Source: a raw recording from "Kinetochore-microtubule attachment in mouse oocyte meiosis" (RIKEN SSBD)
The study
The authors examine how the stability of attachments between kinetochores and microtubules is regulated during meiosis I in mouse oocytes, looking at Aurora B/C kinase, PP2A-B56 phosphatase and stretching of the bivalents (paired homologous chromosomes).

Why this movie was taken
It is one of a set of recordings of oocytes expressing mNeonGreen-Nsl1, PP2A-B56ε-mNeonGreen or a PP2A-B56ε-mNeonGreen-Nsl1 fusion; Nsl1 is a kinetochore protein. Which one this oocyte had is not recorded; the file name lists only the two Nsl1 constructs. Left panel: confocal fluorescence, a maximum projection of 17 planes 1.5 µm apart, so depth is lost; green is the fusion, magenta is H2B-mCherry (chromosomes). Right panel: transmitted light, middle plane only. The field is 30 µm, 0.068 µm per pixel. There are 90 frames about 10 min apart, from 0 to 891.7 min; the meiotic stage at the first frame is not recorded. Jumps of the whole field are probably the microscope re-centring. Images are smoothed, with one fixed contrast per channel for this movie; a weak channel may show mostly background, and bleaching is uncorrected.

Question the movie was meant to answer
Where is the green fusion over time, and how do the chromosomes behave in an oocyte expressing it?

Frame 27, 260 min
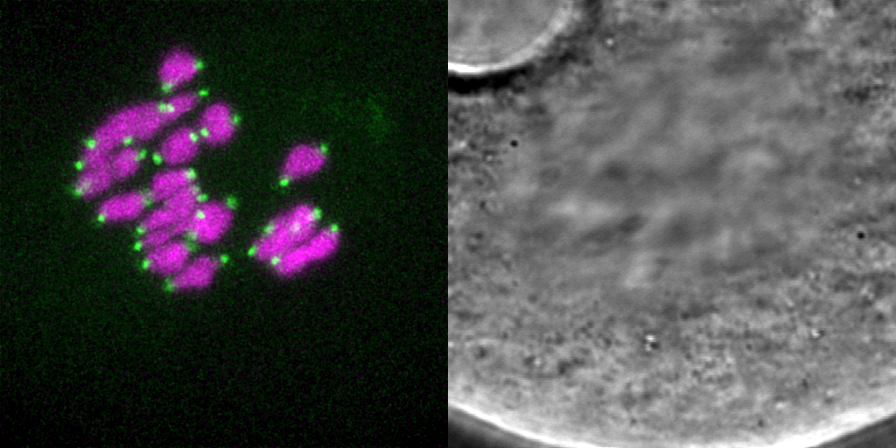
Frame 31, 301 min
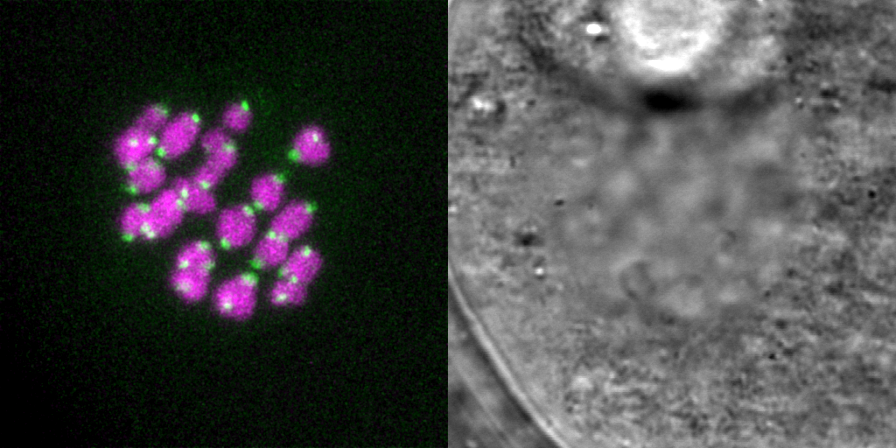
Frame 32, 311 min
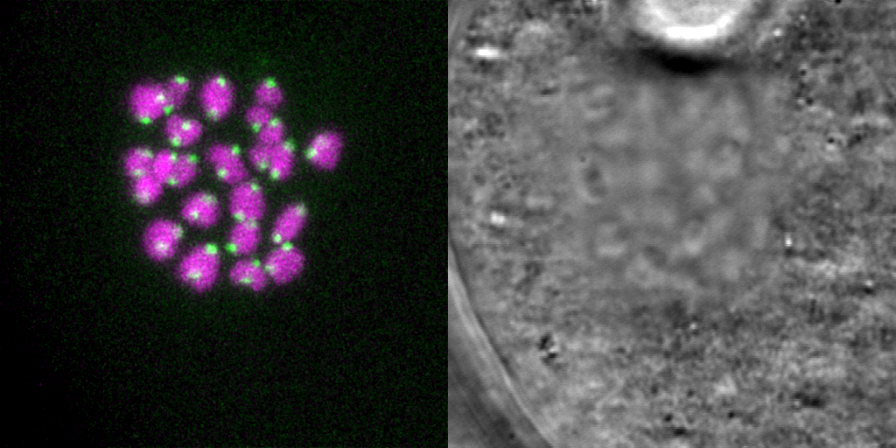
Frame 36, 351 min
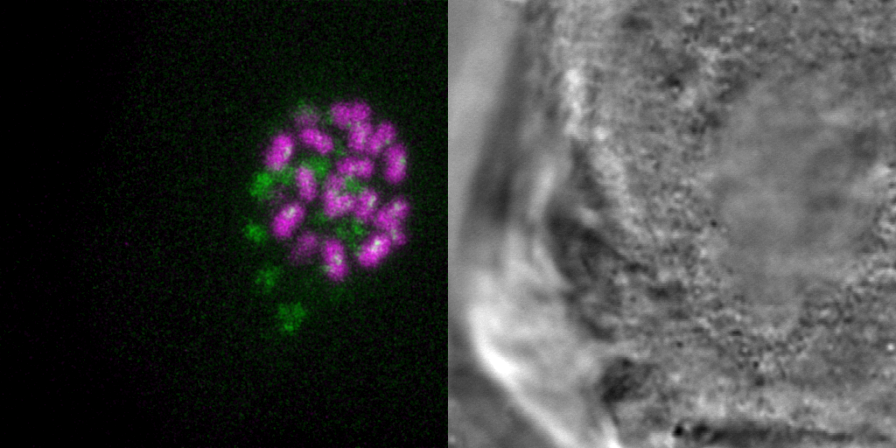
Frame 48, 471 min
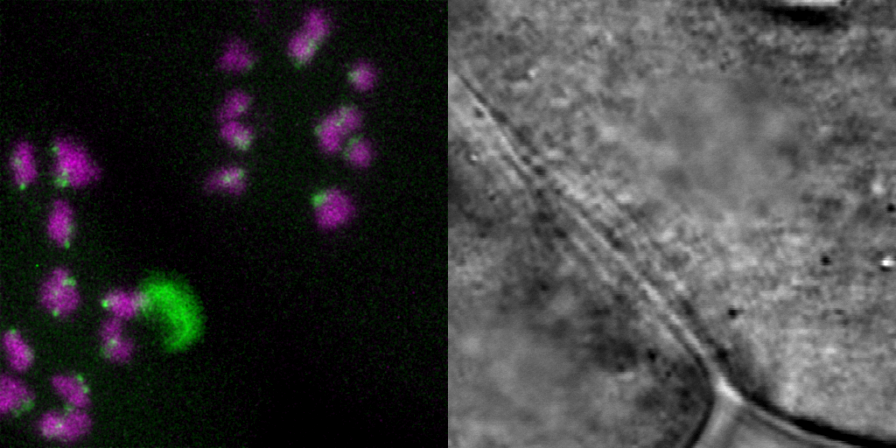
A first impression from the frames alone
Separate fusion-positive clumps at anaphase I may merge into one ring-shaped midbody. Seen: at 351 min several ragged clumps lie between chromosomes seen end-on, and others trail beyond them in a loose arc, some without chromatin. By 381–401 min there is one compact bright body near the contact, later resolved as a ring. Inference: midzone bundles may carry the fusion and be gathered into the midbody as the furrow closes. Established knowledge: PP2A-B56 is reported at the central spindle in somatic anaphase, whereas Nsl1 alone has no obvious reason to go there. The midzone signal might therefore help identify the construct. Autofluorescence or overexpression aggregates remain possible, and the merging itself falls between sampled views.

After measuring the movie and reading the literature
Green tag in midzone clumps, then a ring
In two of four mouse oocytes carrying a green-tagged kinetochore or phosphatase protein, the tag appeared in ragged clumps between or beyond the separating chromosomes and was later seen as one compact ring, probably the midbody that briefly links egg and polar body, although the change from clumps to ring was not filmed.

The decisive tests, a microtubule or midbody marker and continuous imaging, do not exist in this dataset. What follows is about two of four oocytes.

When an oocyte divides, microtubules between the separating chromosomes bundle into a midzone, and the furrow squeezes them into a midbody between egg and polar body. In the main movie the green fusion sits on kinetochores until frame 35. At frame 36 ragged clumps lie among and beyond the chromosomes, the isolated ones 2.5-3.8 um2 and free of red. The field then jumps and they are lost at 37-38. A compact body enters at 39-40 and a ring is resolved at frame 56 beside the polar-body chromosomes.

L22 repeats the sequence. Its midzone is bare at frame 24, holds a plate of 23 green peaks at frame 25, and by frame 27 there is a single ring. Frame 26 misses the structure. So clumps and ring are seen in two oocytes and the merger in none. The total signal does not settle it: similar before and after in L22, where both objects are cut by the field, but about eight-fold higher in main's ring than in its countable clumps. Most L22 peaks also join when thresholded. Maximum projection can join, overlay or flatten such shapes, but cannot put green where there is no chromatin.

L1 showed no convincing clumps with its midzone partly in view, and L9 lost its field at the critical time. I therefore do not extend the claim beyond the two positive oocytes.

The best reading is recruitment to midzone bundles that become the midbody, about 0.8. PRC1 and MKLP1 follow that course in mouse oocytes, and remain in the midbody remnant (PMC10654508). Aggregates or debris are less likely because the clumps appear only after anaphase onset.

The reader's idea that the midzone signal identifies the construct is not supported. B56 has a known route to the central spindle in somatic cells and worm meiosis, but Nsl1 is not excluded. Positive oocytes have low cytosol, which might suggest an Nsl1-containing construct; yet main's kinetochore contrast also rises with time and all four movies begin with nuclear foci. Kinetochore signal falls as the midzone fills, but in L22 part of that fall is one chromosome set leaving the field.

The source paper's text and Figure S5E were not available. Ten searches and the passages opened gave no report of B56 or Nsl1 in the mouse meiotic midbody. I score this as a new case of a known kind.

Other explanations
Targeting mechanism (given midzone recruitment), undecided:
A. Through B56 (KIF4A-PP2A-B56 route), about 0.45. For: B56 on central spindles in somatic cells (Bastos 2014, cited in PMC7108865) and worm meiosis. Against: L1 and L9, whose kinetochores fill late from a high cytosolic pool as B56 alone might, show no midzone signal; but L9 is untestable and L1 only partly.
B. Through Nsl1/Mis12-Ndc80, about 0.3. For: both positive oocytes have low cytosol. Against: main kinetochore contrast also rises (7 to 40), and L1 and L9 also have bright nuclear foci at frame 1, so these features do not separate constructs; no report found of Nsl1 there. The rest, about 0.25, is other or combined.
Alternatives to midzone recruitment:
C. Overexpression aggregates swept into the furrow, about 0.1. Against: appear only after anaphase onset in both oocytes. Dose unknown, so not excluded.
D. Autofluorescent debris or polar-body material, about 0.05. Against: same sequence twice. No uninjected control; remains possible for the L1 patch.
E. Kinetochore material left behind at the midzone, about 0.05. Kinetochore signal falls (main 2360 at frame 35 to 175 at 40; L22 2359 to 316), but L22 frame 24 contains both chromosome sets and frame 25 one, so the per-set fall is nearer four-fold, and thresholding drops dim spots. Redistribution is neither shown nor excluded.

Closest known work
Nearest: PMC10654508 (passages opened). MKLP1, PRC1 and MKLP2 at the mouse anaphase-I midzone, then MKLP1/PRC1 in the meiotic midbody and remnant, with live MKLP1-GFP. Same place, timing and persistence; different proteins. What is left as new: a B56 and/or Nsl1 fusion following that route, in 2 oocytes, construct unknown.
PMC7787666 (passages opened): B56 and PP2A scaffold on the C. elegans meiosis-I central spindle, BUB-1 dependent. Same protein family and stage; worm, no Nsl1 fusion.
PMC7108865 (passages opened): KIF4A-B56, citing Bastos 2014 for the somatic central spindle.
PMC12357305 (passages opened): review; KIF4A may redirect B56 to the central spindle in anaphase.
PMC7253481 (passages opened): Ndc80 recruits Prc1 to mouse oocyte kinetochores; Prc1 at the midzone in anaphase I.
PMC10979585 (abstract only): KIFC3, centromere then midbody in mouse oocytes.
PMC13336412, PMC1868777, PMC5268449, PMC7072534 (passages opened): no B56 or Nsl1 at the mouse meiotic midbody in the passages read.

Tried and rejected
H2B bleed-through: rejected (isolated clumps red 0.01-0.07). Saturation: rejected at frame 36; later rings contain saturated pixels in some frames (602 and 901 at 55-56), so their sums are lower limits.
Projection: overlaying depths can make midzone clumps seem to lie among the chromosomes, can join clumps (L22 plate), and can make a ring from a disc, tube or shell; it cannot make green signal without chromatin. Field jumps and limited depth can explain why clumps vanish at 37-38; they do not explain the same sequence in L22. Smoothing and gamma affect areas and peak counts. Frames were read consecutively around the event, so excerpting did not create it.
Signal conservation as proof of merging: dropped (edge-cut objects, maximum projection, eight-fold rise in main). Naming the construct from cytosol and kinetochore kinetics: dropped; contrast main 7 to 40, L22 11-55 without trend, L9 1.4 to 16, L1 0.4 to 1.9, GV foci in all four. L9 as a negative control: dropped. Global threshold in L1 failed (whole cytosol segmented); local background used, whose counts at L1 84-86 and L9 29-31 include kinetochores. A check failed with a script error.

